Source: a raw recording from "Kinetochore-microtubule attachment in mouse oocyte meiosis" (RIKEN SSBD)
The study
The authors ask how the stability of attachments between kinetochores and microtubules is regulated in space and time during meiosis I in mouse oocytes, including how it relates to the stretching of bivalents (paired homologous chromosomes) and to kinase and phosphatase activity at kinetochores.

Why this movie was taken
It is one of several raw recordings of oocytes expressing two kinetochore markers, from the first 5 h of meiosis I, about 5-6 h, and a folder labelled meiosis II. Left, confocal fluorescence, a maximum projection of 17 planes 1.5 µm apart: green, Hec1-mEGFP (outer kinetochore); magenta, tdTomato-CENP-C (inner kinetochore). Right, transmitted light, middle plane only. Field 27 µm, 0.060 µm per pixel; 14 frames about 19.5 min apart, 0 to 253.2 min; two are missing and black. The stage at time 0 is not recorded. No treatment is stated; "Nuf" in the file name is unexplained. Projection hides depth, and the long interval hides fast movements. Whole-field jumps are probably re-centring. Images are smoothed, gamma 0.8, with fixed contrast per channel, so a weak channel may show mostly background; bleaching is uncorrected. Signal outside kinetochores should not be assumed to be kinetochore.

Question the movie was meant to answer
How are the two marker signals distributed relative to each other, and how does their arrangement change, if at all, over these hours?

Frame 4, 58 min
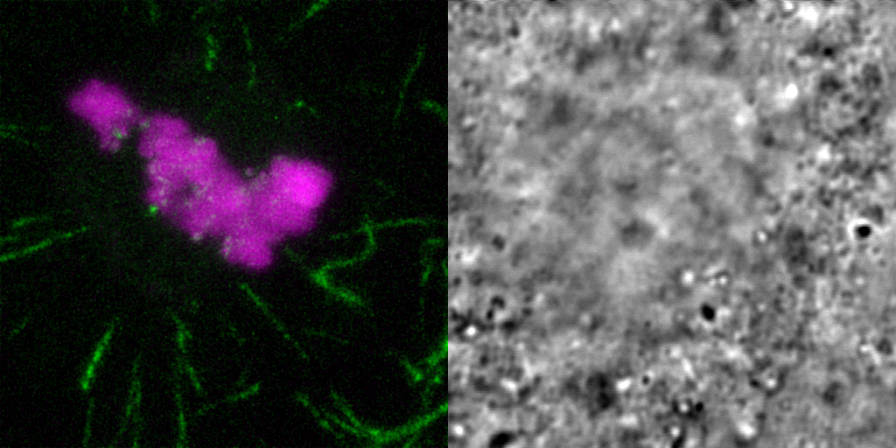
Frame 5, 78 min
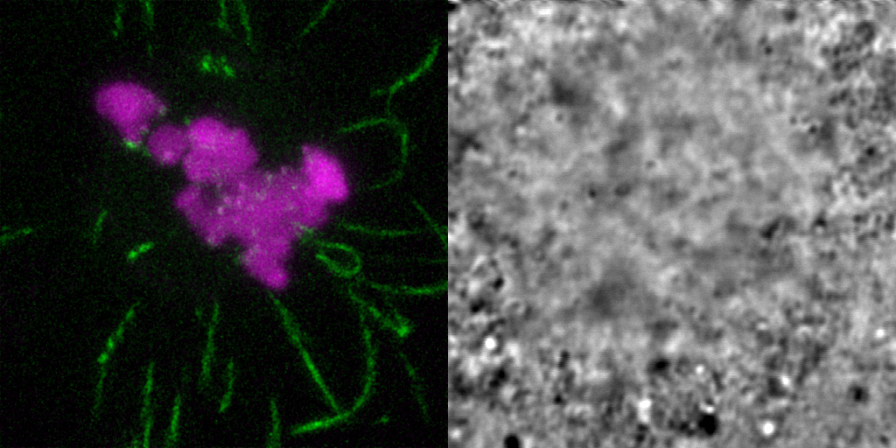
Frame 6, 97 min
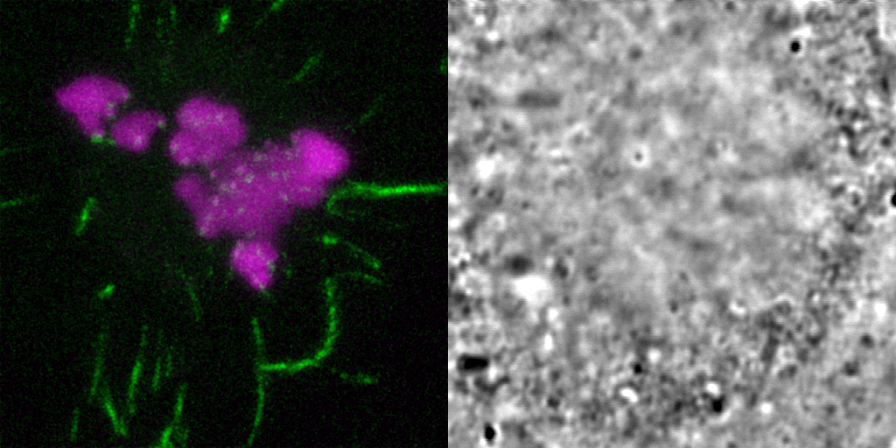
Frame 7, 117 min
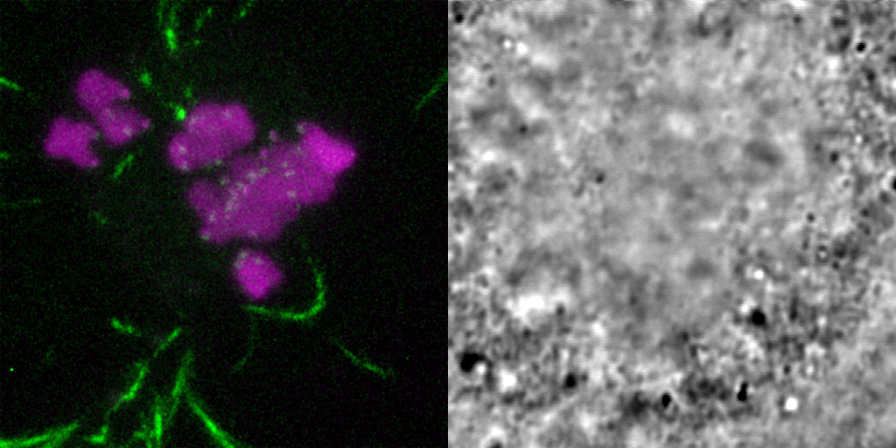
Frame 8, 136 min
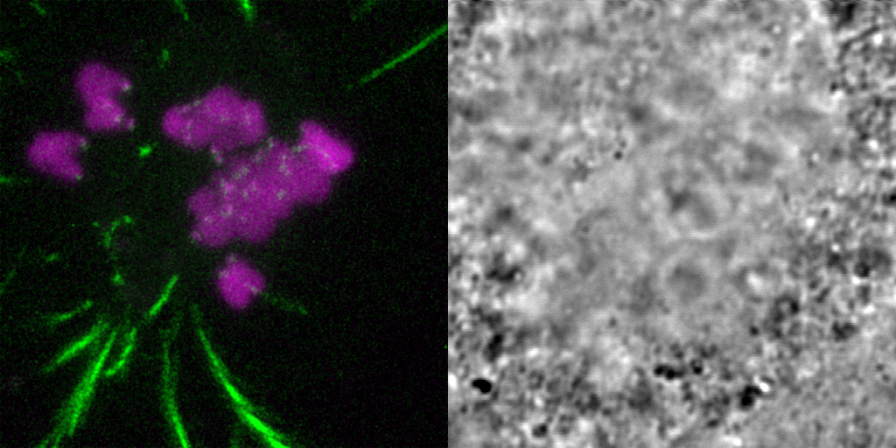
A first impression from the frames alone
Cytoplasmic Hec1 filaments curl into tight hairpins and merge into thick bundles, unlike ordinary single microtubules. Frames: short thin filaments at 0 min become long and thick. At 78-97 min some bend into hooks and loops only about 1-2 µm in radius. By 136 min thick straight bundles fan out and are brighter than kinetochore Hec1. Known: single microtubules are stiff, so bends this tight need compression, motors or crosslinking; Hec1 binds microtubules and pairs with Nuf2. Inference: they may be microtubules crosslinked by excess Hec1, perhaps with co-expressed Nuf2 if that is what 'Nuf' in the file name means, or Hec1 polymers not built on tubulin. Either way, expression of the marker could alter the cytoplasmic microtubules and compete with the spindle.

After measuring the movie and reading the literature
Kinetochore marker also coats curved cytoplasmic filaments
In four of four mouse eggs given extra fluorescent Hec1, a chromosome-attachment protein, the protein also lights up filaments in the surrounding cytoplasm, a minority of which bend into hooks and loops; they are probably microtubules, but that was not tested.

Three tests this finding needs cannot be run: tubulin co-imaging, a control without the reporter, and fast z-stacks. Identity, cause and merging are therefore untested.

What is seen is simpler. In four of four oocytes recorded early in meiosis I, Hec1-mEGFP marks cytoplasmic filaments as well as kinetochores. Some bend strongly. In the main movie a loop and a hook have projected radii of about 0.6-0.7 µm, and three other chosen structures 0.9-1.4 µm; a sixth is gentle at 2.8 µm. These were picked by eye. An unselected but imperfect screen flagged 11 of 141 segments, so tight bends are a minority. The maximum projection of planes 1.5 µm apart cannot invent the filaments, but could distort a radius or turn a crossing into a loop.

The bundling claim is weaker. Signal per length doubles in two of four oocytes (main, L16), and falls or stays flat in L26 and L6. In the main movie total filament signal triples while measured length rises; merging alone should conserve signal and shorten total length. L16 fits merging better. Width hardly changes, and no filament was followed into a bundle. New binding, rising expression or faint filaments missed at the start could explain the brightening.

Filaments almost leave the field in three of four oocytes; L16 keeps them. Kinetochore spots persist, so bleaching alone is unlikely, but the small field cannot show the whole egg. A few rods remain in the 5 h movie; none were seen in the one MII movie opened.

My reading is that exogenous Hec1, probably with Nuf2, coats cytoplasmic microtubules (about 75%). Both proteins have microtubule-binding heads, and a later protocol co-injects NUF2 with NDC80-GFP. Speaking against it, the spindle shows mostly haze while cytoplasmic filaments are bright, although some filaments overlie the spindle area. A polymer without tubulin remains possible (about 15%). That the marker reshapes the microtubules is only about 30% likely on this evidence. Published effects of exogenous Hec1 in oocytes (metaphase I arrest) and HeLa cells make it plausible, not shown.

The nearest paper opened is PMC12214816, with the same type of reporter; the passages read describe no such filaments. Another reports extranuclear Hec1 in GV oocytes. The source paper was not available beyond its abstract. What remains is a caution about this marker in these four oocytes, not a new mechanism.

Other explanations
1. Passive label (about 45%, inside the microtubule reading): ordinary or naturally bundled microtubules made visible by Hec1. For: bent microtubules are common in cells (general knowledge); no brightening in L26 and L6. Against: signal per length doubles in main and L16. More reporter protein being made over time could also do this, and was not tested. 
2. Hec1 or Hec1/Nuf2 polymers not built on tubulin (about 15%). For: brighter outside than inside the spindle; tight bends; signal grows in main without loss of length. Against: network-like array in L6; no report of such polymers returned by the searches. 
3. Another filament bound by the marker (about 5%). No positive evidence. 
4. Artefact (under 5% for the filaments). They recur in four oocytes and have no magenta counterpart in the supplied composite. Individual loops are less safe: a maximum projection of planes 1.5 µm apart can join crossings or distort radii. 
5. Disappearance caused by bleaching, depth or re-centring (about 20% as main cause). Against: kinetochore spots persist and L16 keeps filaments. For: the field is 27 µm wide, so filaments may remain elsewhere.

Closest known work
NEAREST: PMC12214816 (opened, passages read). Same: mouse oocytes, tagged NDC80, NUF2 mRNA co-injected in one assay. Differs: passages found for filament, bundles and cytoplasmic do not describe Hec1-coated cytoplasmic filaments. What is left as new is only the description of that labelling and its strong bends in four oocytes. 
PMC3659288 (opened, passages read): in GV mouse oocytes most Hec1 lies outside the nucleus and reaches kinetochores after GVBD. Same: early extranuclear Hec1. Differs: linked to cyclin B2; no filaments in the passages. 
PMC7253481 (opened, passages read): Ndc80/Nuf2 heads bind microtubules; work is on kinetochores and spindle bipolarisation. 
PMC12056248 (opened, passages read): most wild-type oocytes expressing WT HEC1 constructs arrest in metaphase I. Same: exogenous Hec1 can perturb oocytes. Differs: checkpoint and alignment, not cytoplasmic microtubules. 
PMC3030568 (opened, passages read): N-terminally tagged EGFP-Hec1 in HeLa gives multipolar spindles with microtubule bundles and nocodazole-resistant microtubules, mostly at kinetochores. 
PMC6516834 (search listing only): bending of Ndc80 regulates its microtubule binding. Only passages of each paper were read, and figures were not seen.

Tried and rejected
Ridge totals in a check included kinetochore clusters; a check adds a length cut. Automatic curvature broke filaments at crossings; six chosen structures were re-traced. Radial ordering: weak and inconsistent. Transfer of Hec1 from filaments to kinetochores as filaments vanish: no clear trend; spot medians are noisy and overlap filaments (main 674 to 1028, L16 743 to 937, L26 1146 to 1506, L6 variable). Elongated objects listed in the MII movie are edge detections and kinetochore clusters. Link to spindle shape: L16 stays round and keeps filaments, but the main movie loses them without an obvious bipolar shape; n = 4 is too few.

